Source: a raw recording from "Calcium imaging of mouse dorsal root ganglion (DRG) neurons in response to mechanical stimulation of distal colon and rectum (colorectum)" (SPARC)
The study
The authors image whole mouse dorsal root ganglia (DRG), ex vivo and still connected to the colorectum, to find which sensory neurons respond to mechanical and chemical stimuli there and in which ganglia they lie.

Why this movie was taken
One of many recordings across ganglia and stimuli, not chosen for its content. L5 DRG, male, 26.4 weeks, zymosan group (not explained in the record). Stimulus, read from the file name: mucosal shear (fluid flow along the colorectal lining); onset not recorded. VGLUT2 sensory neurons express GCaMP6f (brighter when calcium rises); only a small share of a ganglion's neurons serve the colon. Widefield. Top: fluorescence, reduced in size. Bottom: same field, aligned, each spot's rise over baseline relative to its surroundings (black none, white 4%), lightly smoothed; it hides field-wide changes, and focus shifts, movement or debris can light it up. Rings or crescents there when tissue shifts are probably dust. 175 frames, about 35 s (estimated from other recordings), one in 12 kept, so brief events can be missed. Scale unknown. "Lyr1" may mean a focal layer (unsure).

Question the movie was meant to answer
Do any neurons in this ganglion change fluorescence during the recording, and if so where and when?

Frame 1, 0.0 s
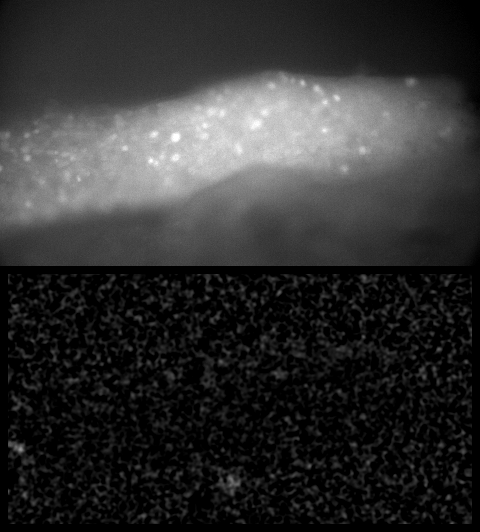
This L5 ganglion holds the cell bodies of sensory neurons whose peripheral axons reach the body's tissues and whose central axons enter the spinal cord. Only a few of them are expected to serve the colorectum. Shear along the mucosa should deform or otherwise excite their endings, directly or through signals from the epithelium. If spikes follow and invade the soma, voltage-gated calcium channels open and GCaMP6f brightens, typically rising quickly and decaying over a second or more as calcium is cleared. The recording asks whether any VGLUT2 neuron here does this.

For now the ganglion looks quiet. Scattered somata stand out against the hazy glow of out-of-focus neurons and fibres, but their steady brightness could reflect high GCaMP expression, raised resting calcium, or simply good focus, so a bright cell is not necessarily a firing one. In the change map, none of the prominent somata rises clearly above the speckled noise. Two weak patches do: one within the ganglion at its cropped end, and one beyond its margin in the dim neighbouring tissue. The second is unlikely to be a ganglion neuron, and the first could be a small calcium rise or a focus or motion effect. Whether shear has begun is unknown.

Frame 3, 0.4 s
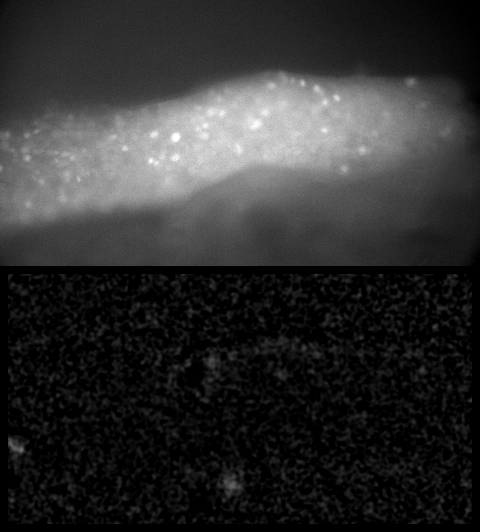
The neurons still show no convincing calcium response over these 0.4 s. None of the bright somata brightens as a discrete, cell-shaped spot. Spikes invading a soma should usually raise GCaMP6f within a few hundred milliseconds, so either no spike bursts reached these cells or their signals are too small or too far out of focus to separate from noise.

What does emerge is a faint band following one margin of the ganglion, with a weak bright patch next to a dark one just inside it. A rise tracing the tissue edge, and paired gain and loss, fit a slight shift or tilt of the ganglion, or dust, better than many neurons firing together, though a small calcium rise in the patch cannot be excluded. The two earlier patches, at the cropped end and in the neighbouring tissue, persist in place without a clear transient, which makes a spike-driven response there less likely. Nothing here shows whether shear has begun.

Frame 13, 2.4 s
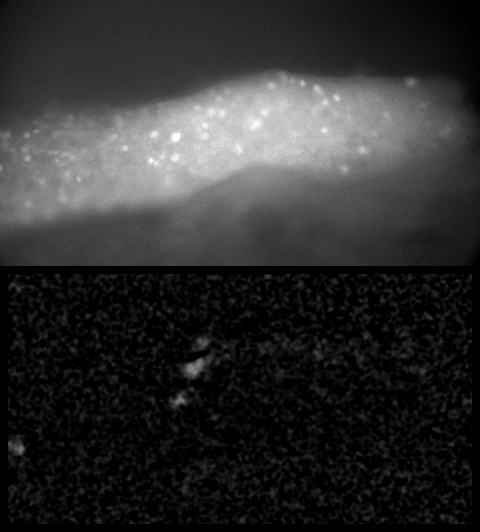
Part of the ganglion has probably been displaced, rather than a group of neurons having begun to fire. A faint patch appears at one side of the brightest soma between 1.0 and 1.4 s, as the loss just inside the margin deepens, then sinks and climbs again from 2.2 s. By 2.4 s it forms the inner end of a short row of patches that brightens abruptly, running from just outside the margin into the ganglion. A dark slit splits the row, and the patch just inside the margin lies where the map showed a loss before. Spiking would not light up ground beyond the neurons or pair gain with loss, whereas tissue or dust sliding across a sharp edge would do both. The patch in the neighbouring tissue fades by the same moment, as a shift or focus change could explain.

The innermost patch deserves watching because it overlaps the brightest soma and began before the edge patches. Its rise could be calcium entry after spikes, but it spreads past one side of the cell instead of filling it, and a bright cell gives a large false change when nudged slightly. A rise confined to the soma that decays over a second or so would favour calcium. Otherwise, no soma shows a convincing response.

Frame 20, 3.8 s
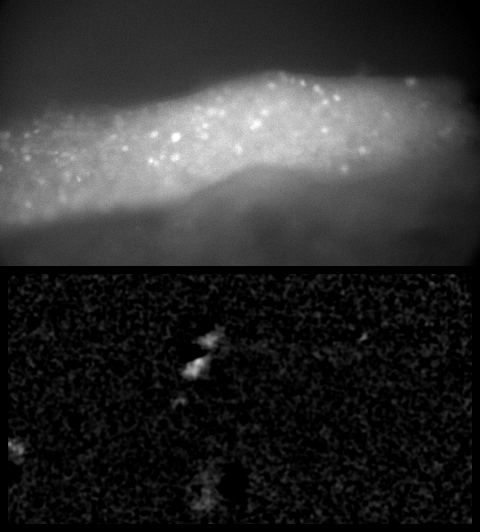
The tissue is probably still shifting, while one neuron remains a doubtful candidate for a calcium response. The patch over the brightest soma fades gradually after 2.6 s to a faint remnant by 3.8 s. That pace would suit calcium being cleared after a short spike burst, but it would equally suit the cell easing back after a nudge. Its ragged, off-centre shape, and a first faint rise that came as a loss deepened near the margin, keep motion the likelier cause, so my earlier test of decay alone was too generous.

The rest looks mechanical or like drifting dust. The patch outside the margin grows and creeps along it, beyond any neurons, while the one just inside persists without decaying. From about 3 s, a diffuse gain beside a dark loss also develops in the neighbouring tissue. A tiny spot farther along the margin flickers at a faint bump on the edge, too inconsistent to call a cell firing. No other soma responds convincingly.

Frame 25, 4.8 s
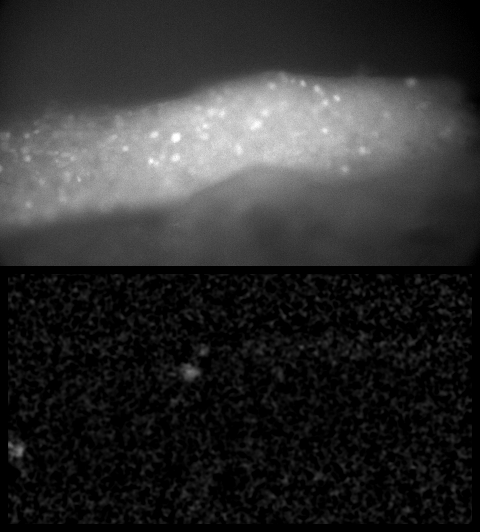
The ganglion is probably settling back toward its earlier position, or dust is leaving the light path, rather than a set of neurons clearing calcium. After 4.0 s the patch outside the margin shrinks, the dark slit fills in, and the gain-loss pair in the neighbouring tissue disappears by about 4.6 s. Calcium clearance could dim a neuron, but not erase a loss or a signal beyond the ganglion at nearly the same time.

The patch just inside the margin, which I described as persisting, now fades too, contracting to a small rounder spot by 4.8 s. A single neuron's decaying calcium signal could look like this, but fading alongside the outer patch makes a shared mechanical cause likelier. The brightest soma's remnant sinks into the noise without a second rise, so it offers no further sign of firing. Only the patch at the cropped end holds steady, and no other soma responds convincingly.

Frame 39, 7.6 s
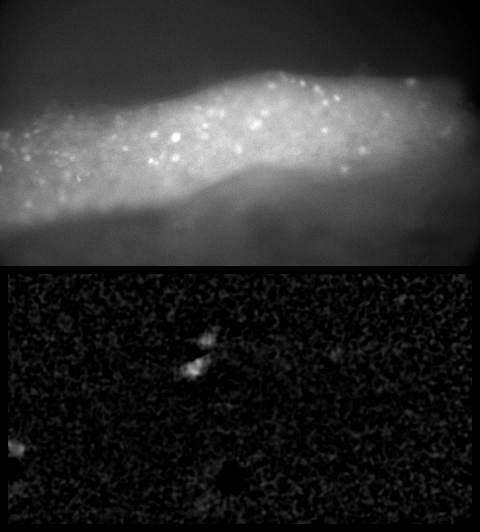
Part of the ganglion is probably being moved a second time, with no neuron yet showing a clear calcium response. The patch just inside the margin fades away by 5.8 s, then returns at 6.2 s as a thin streak flanked by losses, thickens by 6.6 s and is brighter still at 7.6 s, when its partner outside the margin returns. A neuron refiring could brighten one soma, but not change its outline this way or light up ground beyond the ganglion.

The brightest soma brightens faintly at 6.2 s, together with the streak, and is back in the noise by 6.6 s, further weakening it as a candidate. The bump on the edge flickers at 6.2 to 6.6 s, and the loss in the neighbouring tissue comes and goes. Repeated tissue movement, perhaps transmitted from the stimulus or bath flow, or drifting dust would explain this. A very faint new spot near somata farther along the ganglion appears only at 7.6 s, too weak to call.

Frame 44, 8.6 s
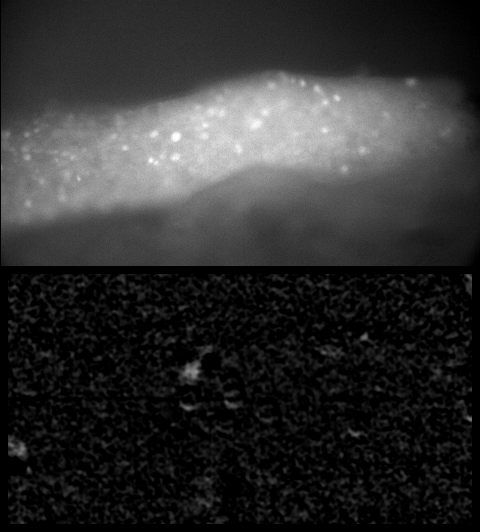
The whole ganglion now appears to move, and still no neuron shows a convincing calcium response. From about 8.0 s, thin crescents of similar orientation emerge at widely separated places, beside the brightest soma, deeper in the ganglion and near a soma by the opposite margin, along with a blank strip at the frame edge from realignment. These crescents are probably fixed dust displaced when the moving tissue is aligned. Calcium entering neurons should fill somata, and the brightest soma itself does not rise.

The pair at the margin follows a different course: both patches are strong at about 8.0 s, then the outer one breaks up by 8.6 s as a loss opens beside it, while the inner dims more slowly. They arose before the crescents, so drifting debris or local distortion now looks likelier than the partial displacement I proposed. The spot at the edge bump returns with the crescents, supporting movement there. The faint spot near the farther somata remains too diffuse to call.

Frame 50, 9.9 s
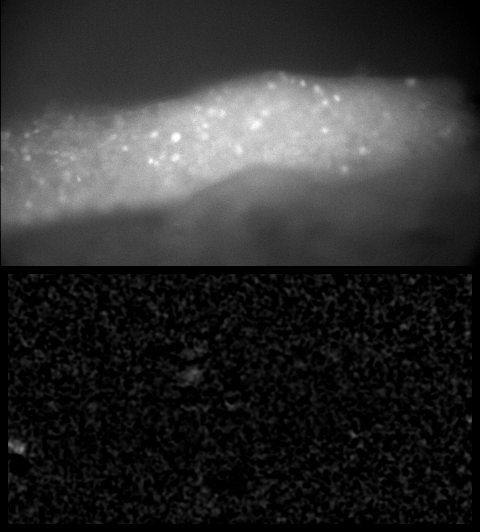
The ganglion is probably easing back toward its earlier position, and its neurons remain without a convincing calcium response. From about 9.1 s the crescents weaken at all their scattered sites, leaving only traces by 9.9 s, and the blank realignment strip narrows. Such a shared retreat supports whole-tissue movement, since separate neurons would be unlikely to clear calcium in step. The spot at the edge bump fades with them, as does the faint signal near the farther somata, which strengthens neither as a cell.

The patch just inside the margin nearly vanishes by 9.5 s, then returns weakly at 9.7 s while the crescents are still fading. A neuron refiring is possible, but the patch is diffuse, has a fainter companion toward the margin and matches no prominent soma, so drifting debris or local distortion remains likelier. The patch at the cropped end, until now the steadiest, flattens as a loss opens beside it from about 9.3 s. That pairing also suggests movement or dust rather than sustained calcium entry.

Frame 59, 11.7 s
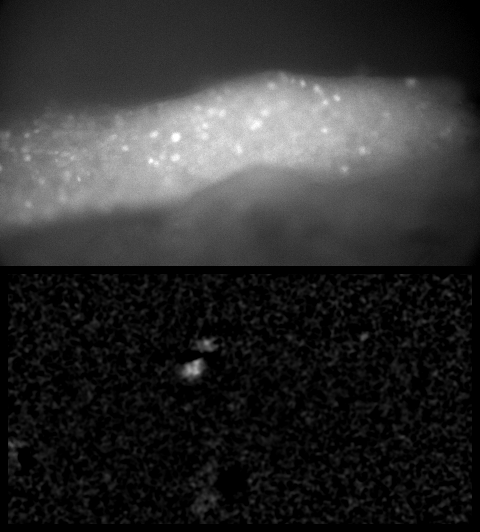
A local part of the ganglion's margin is probably being distorted for a third time, and still no neuron shows a convincing calcium response. The patch just inside the margin builds gradually from about 10.1 to 11.7 s, and its partner beyond the ganglion rejoins it by 10.9 s across a dark slit. Repeated spike bursts could make one soma climb this slowly, but would not also brighten ground outside the neurons.

The pair returns at the same place roughly every four seconds, which makes randomly drifting debris less likely than my last two notes suggested. Rhythmic flow or pumping could be rocking the tissue, though three rounds are too few to be sure. The crescents do not return, so this round need not involve a whole-ganglion shift.

The gain-loss pair in the neighbouring tissue and the edge-bump spot are back by 11.7 s, as the cropped-end patch fades; movement or focus could explain all three. The brightest soma stays in the noise.

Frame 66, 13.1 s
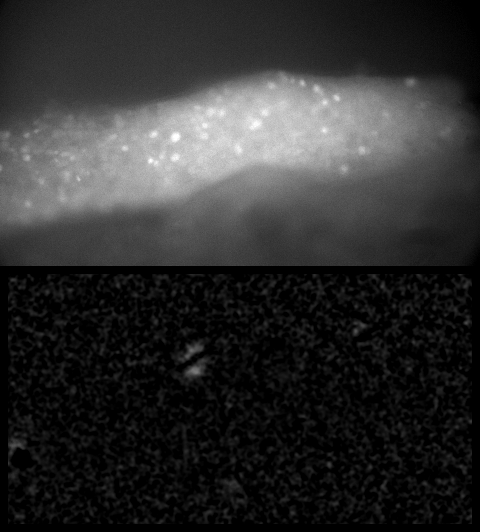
The distortion at the ganglion's margin is probably relaxing from its third round, and still no neuron shows a convincing calcium response. The paired patches stay strong until about 12.7 s, then both dim by 13.1 s. Before fading, the outer patch slides along the margin while the slit tilts and narrows, leaving two roughly parallel bands. Calcium in a soma should brighten and dim in place, so this reshaping around a line of loss suggests an edge or a strand of debris moving. The decline also keeps the roughly four-second rhythm possible.

In the neighbouring tissue, the gain-loss pair disappears by about 12.5 s, and a faint gain lies near the former loss at 13.1 s, as back-and-forth movement might produce. The edge-bump spot disappears and returns as a weak streak beside a loss, while the loss at the cropped end deepens again. The brightest soma remains in the noise.

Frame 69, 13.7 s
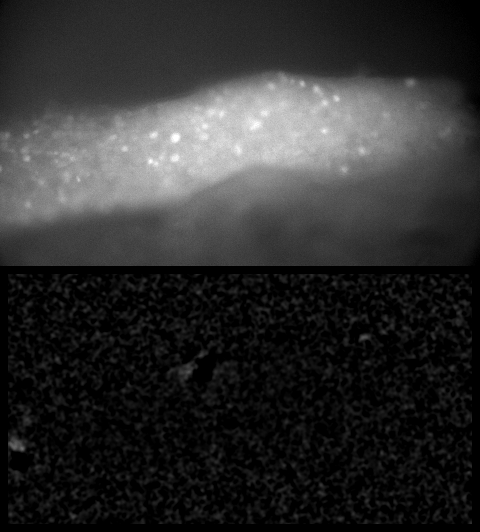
The ganglion's margin is probably swinging through its resting position and being distorted the other way, with no neuron yet showing a convincing calcium response. The paired patches vanish almost together by 13.3 s. By 13.5 s a deep loss overlaps part of the former inner patch, flanked by a new gain toward the cropped end and a thin streak along the margin, and this pattern holds at 13.7 s. Calcium clearance would let a soma fall back to baseline, but would not readily replace its rise with a loss bordered by a gain. So "relaxing" in my last note was incomplete: the signal reverses rather than simply settling.

The inner patch also nearly vanished around 5.8 and 9.5 s, so this third disappearance supports a rhythm of just under four seconds, perhaps driven by flow or pumping. The edge-bump spot disappears and returns as the margin pattern does, and the neighbouring-tissue gain fades by 13.5 s. The gain-loss pair at the cropped end persists, while the brightest soma stays in the noise.

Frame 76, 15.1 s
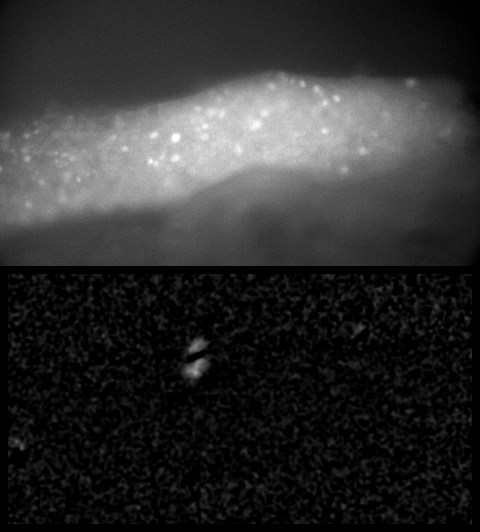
The ganglion's margin is probably being distorted for a fourth time, and still no neuron shows a convincing calcium response. The reversed pattern is gone by 13.9 s and the margin stays quiet at 14.1 s. A gain beside a loss re-forms at 14.5 s, grows at 14.7 s, then snaps by 14.9 s into two bright patches split by a slit along the tissue edge, which hold at 15.1 s. Fast calcium entry could brighten the inner patch this abruptly, perhaps in a faint soma near it, but could not brighten ground outside the ganglion at the same moment.

The return fits the roughly four-second rhythm. This round's abrupt onset, unlike the third's gradual build, suggests jerky rather than smooth movement, perhaps from pumping or contractions of the attached colorectum. The edge-bump spot also vanishes and returns, acquiring a loss beside it, while the cropped-end pair weakens. The neighbouring tissue brightens only fleetingly near 14.1 s, and the brightest soma stays in the noise.

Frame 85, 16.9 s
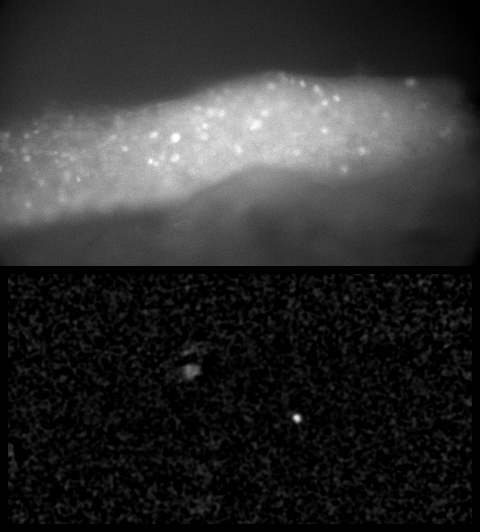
One neuron has very probably just fired, giving the first convincing calcium response of the recording. Between 16.5 and 16.9 s a compact, round spot appears from noise inside the ganglion, toward the margin opposite the flickering pair. In the fluorescence, a small soma now stands out there from what was only haze. The rise fills a cell-sized area, has no neighbouring loss and leaves nearby somata unchanged, unlike the movement signals so far. A burst of spikes invading the soma and opening its calcium channels would explain the speed. Passing debris is less likely, and a decay in place over the next second or so would help exclude it. Mucosal shear may have driven the neuron, but spontaneous firing is possible because stimulus onset is unknown.

The margin pair dims unevenly, the outer patch first, suggesting that the fourth distortion is easing. The edge-bump spot flickers near 15.7 s and the cropped-end patch fades after 16.1 s, neither resembling this response.

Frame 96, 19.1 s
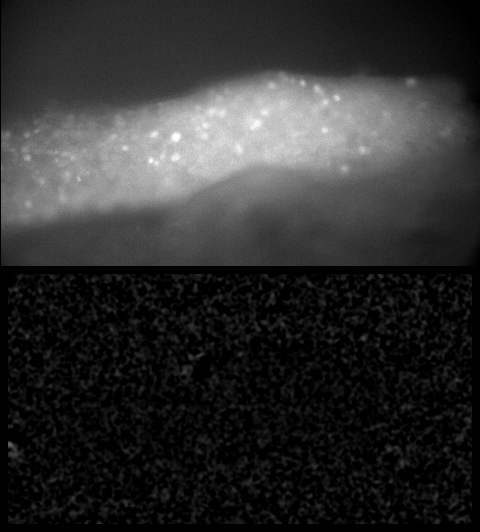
The neuron that fired has returned to near baseline, strengthening the case for a real calcium response. Its spot, about 5.5% above its surroundings at 16.9 s, dims in place by 17.3 s, keeping its round shape, and is lost in noise by 17.7 s; by 19.1 s the soma has sunk back into the haze. Closed calcium channels, with buffering and extrusion, would explain this fall. In similar ganglia, single spikes usually raise GCaMP6f by more than 3% and the signal recovers over 1 to 2 s [PMC6513768], so the cell probably fired only one or a few spikes, although noise would hide a weak tail. It has not fired again by 19.1 s in the kept frames, so nothing yet shows sustained drive from shear.

The margin brightens again at 17.3 to 17.7 s while the neuron dims, so the two are separate. My note that the fourth distortion was easing was premature. The pair then weakens, partly recovers and nearly vanishes by 19.1 s, missing the disappearance due near 17 s and weakening the four-second rhythm. The edge-bump and neighbouring-tissue signals return only briefly, while the cropped-end pair flickers on.

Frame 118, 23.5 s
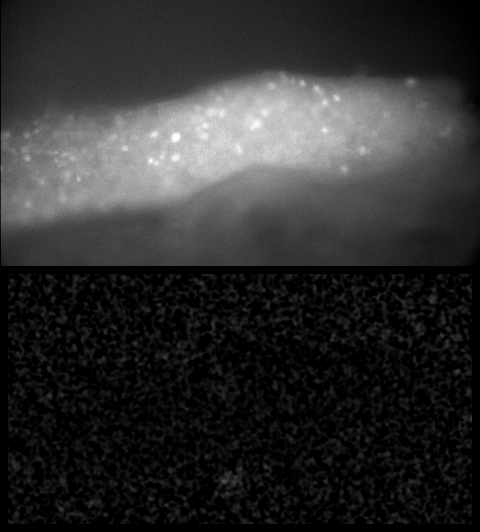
A second cell may have given a small calcium response. Just inside the ganglion, between the flickering pair and the edge bump, a compact round spot appears at 19.9 s, reaches about 2.5% above its surroundings at 20.1 to 20.3 s and fades in place by about 21 s. It has no partner loss, and it persists while the nearby inner patch gives way to a loss at 20.5 s, which favours calcium entry in a small soma over shared movement. No distinct soma stands out there, however, so a structure tipping into focus remains possible.

The neuron that fired near 16.9 s stays at baseline. Sustained shear-driven firing would probably have held or repeated its calcium rise, so either the drive was short, the ending adapted quickly, or the spikes were spontaneous.

The ganglion's margin keeps moving, then quietens. The inner patch returns at 19.9 s, and after its reversal the pair reappears at 21.3 s with the edge-bump spot; by 23.5 s little remains. Two peaks only about 1.4 s apart argue against my four-second rhythm; irregular jolts or a moving strand of debris fit better. The cropped-end patch fades, and a diffuse gain comes and goes in the neighbouring tissue, outside the neurons.

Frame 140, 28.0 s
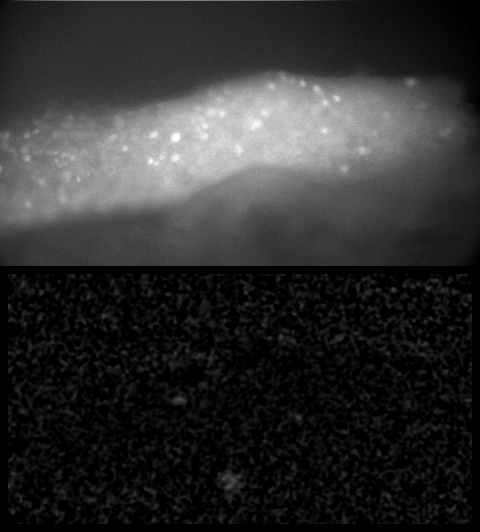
The neuron that fired near 16.9 s fires again, giving a second convincing calcium response. Its soma rises out of the noise between 25.9 and 26.1 s, stays bright at 26.4 s and is almost gone by 26.6 s. The spot is round, lies in the same place and has no neighbouring loss, so calcium entry after spikes explains it better than the tissue movement going on elsewhere. The rise is about 3% above its surroundings, just over half the first, which suggests fewer spikes, though sparse sampling may have missed the peak. A return after some nine seconds of silence suits intermittent firing, evoked or spontaneous.

The brightest soma also gives a signal, but probably through movement. It emerges by 26.6 s, peaks near 27.0 s and is weaker at 28.0 s, a course that would suit a short spike burst. However, the rise is ragged and spills past one side of the soma beside a loss, while the frame edges shift as in the earlier whole-ganglion movement. A calcium rise remains possible.

The margin pair is strong at 24.3 s, gives way to a loss by 24.9 s, returns at 25.7 s with the edge-bump spot and weakens through further reversals, as a rocking edge or strand would. The gain in the neighbouring tissue strengthens and persists, outside the ganglion's neurons.

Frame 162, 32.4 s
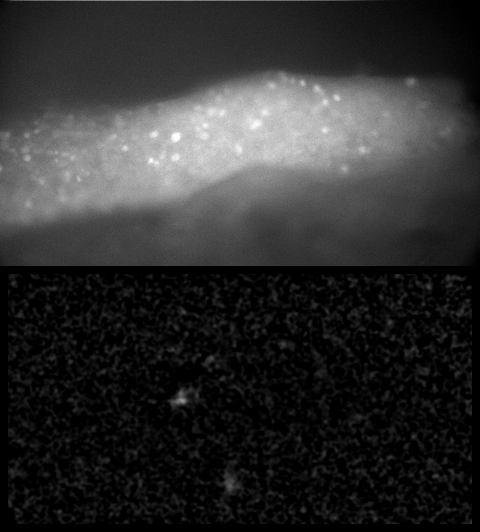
The same neuron fires a third time, about two seconds after its second response. Its soma is bright at 28.2 and 28.4 s, nearly 4% above its surroundings, fades in place by 28.6 s and is back in the noise by 28.8 s. Again the signal is compact and round, with no loss beside it. Repetition at one fixed, cell-sized place makes passing debris very unlikely and a neuron firing one or a few spikes at a time very likely. The shorter gap could mean a stronger drive or simply irregular spontaneous firing. The cell then stays quiet to 32.4 s, so no lasting discharge follows.

The brightest soma's signal returns more strongly, but displacement of the tissue or a moving strand of debris still explains it better than firing. It is gone by 29.0 s, reappears at 31.0 s and peaks near 32.0 s. A neuron receiving repeated spikes could accumulate calcium this way. However, the rise is ragged, sits off-centre and spills past the soma toward the nearby margin, where a loss deepens from 30.2 s. This pairing suggests that one shifting structure affects both places, though a small calcium rise beneath it cannot be excluded.

The gain in the neighbouring tissue persists, then narrows and weakens by 32.4 s.

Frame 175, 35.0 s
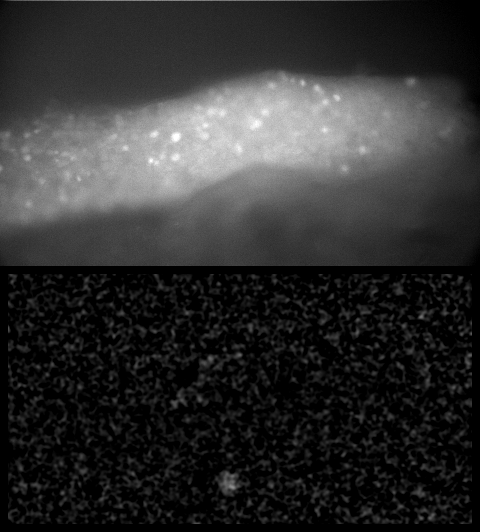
A second cell may be responding near the margin. The compact spot seen near 20 s returns at 33.0 to 33.2 s in the same place, reaches about 3.5% above its surroundings at 33.6 to 33.8 s and fades in place by about 34.8 s. A round spot that recurs without a partner loss fits calcium entering a small soma, more slowly than in the neuron that fired three times. In a distension recording of this ganglion, a spot at the same position stays lit for many seconds, so a fixed cell or structure lies there rather than drifting debris. Doubt remains because no distinct soma stands out, and the spot comes up beside an arc of moving edge and with the edge-bump signal.

The ganglion's margin is probably still being displaced, or a strand is sliding over it. The brightest soma's patch weakens by 33.2 s as that thin arc forms around the neighbouring loss, running from the soma to the tissue edge. Calcium filling a soma would not draw such an outline, so its rise now looks less like firing. The fluorescence also dims by about 1% from 32.2 s, in the empty background too, so light or optics rather than neurons caused it.

The neuron that fired at 16.9, 26.1 and 28.2 s stays at baseline. With no known stimulus onset, its responses cannot be attributed to shear.

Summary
Sensory neurons in this L5 ganglion relay signals from peripheral endings to the spinal cord. Shear could excite colorectal endings directly or through the epithelium. If spikes invade the soma, voltage-gated channels admit calcium and GCaMP6f brightens until buffering and extrusion lower calcium again.

Most somata stayed at baseline throughout. One neuron, barely visible in the haze beforehand, brightened three times as a compact, soma-sized spot, peaking near 16.9, 26.1 and 28.2 s at about 5.5, 3 and 4% above its surroundings. Each rise took a few tenths of a second and faded in place within about 0.8 s, as one or a few spikes would produce. A second, smaller spot inside the margin rose more slowly near 20.1 and 33.6 s and may be another cell.

Most other signals look mechanical. From about 2.4 s, paired gains and losses at one margin appeared and reversed irregularly, extending beyond the neurons. Crescents at scattered sites around 8.0 to 9.9 s probably reflect a whole-ganglion shift. The brightest soma's ragged rises, near 2.6, 27.0 and 32.0 s, lay off its centre beside losses, so they probably reflect movement or a sliding strand.

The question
Yes, very probably one neuron. It lies inside the ganglion toward the margin opposite the flickering pair, and changed fluorescence at 16.7 to 17.5, 26.1 to 26.6 and 28.2 to 28.6 s. Its round shape, fixed place, lack of a neighbouring loss and repetition favour calcium over movement.

A small spot just inside the margin, beyond the flickering pair (19.9 to 20.9 and 33.0 to 34.8 s), is a possible second neuron, since it too is compact and recurs in place, but no distinct soma is visible there. The brightest soma (2.6, 27.0, 32.0 s) remains doubtful; it is too bright in the displayed fluorescence for a small rise to be read there directly. Kept frames can miss brief events and the map hides field-wide changes. With the onset unknown, the movie cannot show that shear drove any response.

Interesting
1. The responding neuron fired in three short events, 9 s and then 2 s apart. Other recordings of this ganglion light up the same place: once in another shear recording and several times in one distension recording, but not in a second one. It may be spontaneously active, or sensitive to both stimuli. In an earlier study of a similar preparation only 7 of 791 colorectal neurons lay in L5, and all were of the class responding only to noxious distension [PMC6513768], so shear drive would be unusual. The firing is very probably real, its cause unknown. Full-rate imaging with timed, repeated shear, then conduction block of the nerve, would show whether it follows the stimulus and arises peripherally.

2. The margin moved in irregular, reversing jolts. Colorectal contractions could be tugging the ganglion through its attached nerves, but bath flow or a loose strand is equally possible. Movement or debris is likely, its source a guess. Filming the colon simultaneously, relaxing its muscle with nifedipine and stopping the flow separately would distinguish these; nifedipine also blocks neuronal L-type channels, so only the movement should be read.

3. Several somata stayed bright without convincing transients. They may express more GCaMP, hold higher resting calcium, be damaged, or simply lie in focus. The steadiness is fairly certain, the reason unknown. Brief high potassium would test excitability, a calcium-insensitive reference would test expression, and a viability dye would test damage.

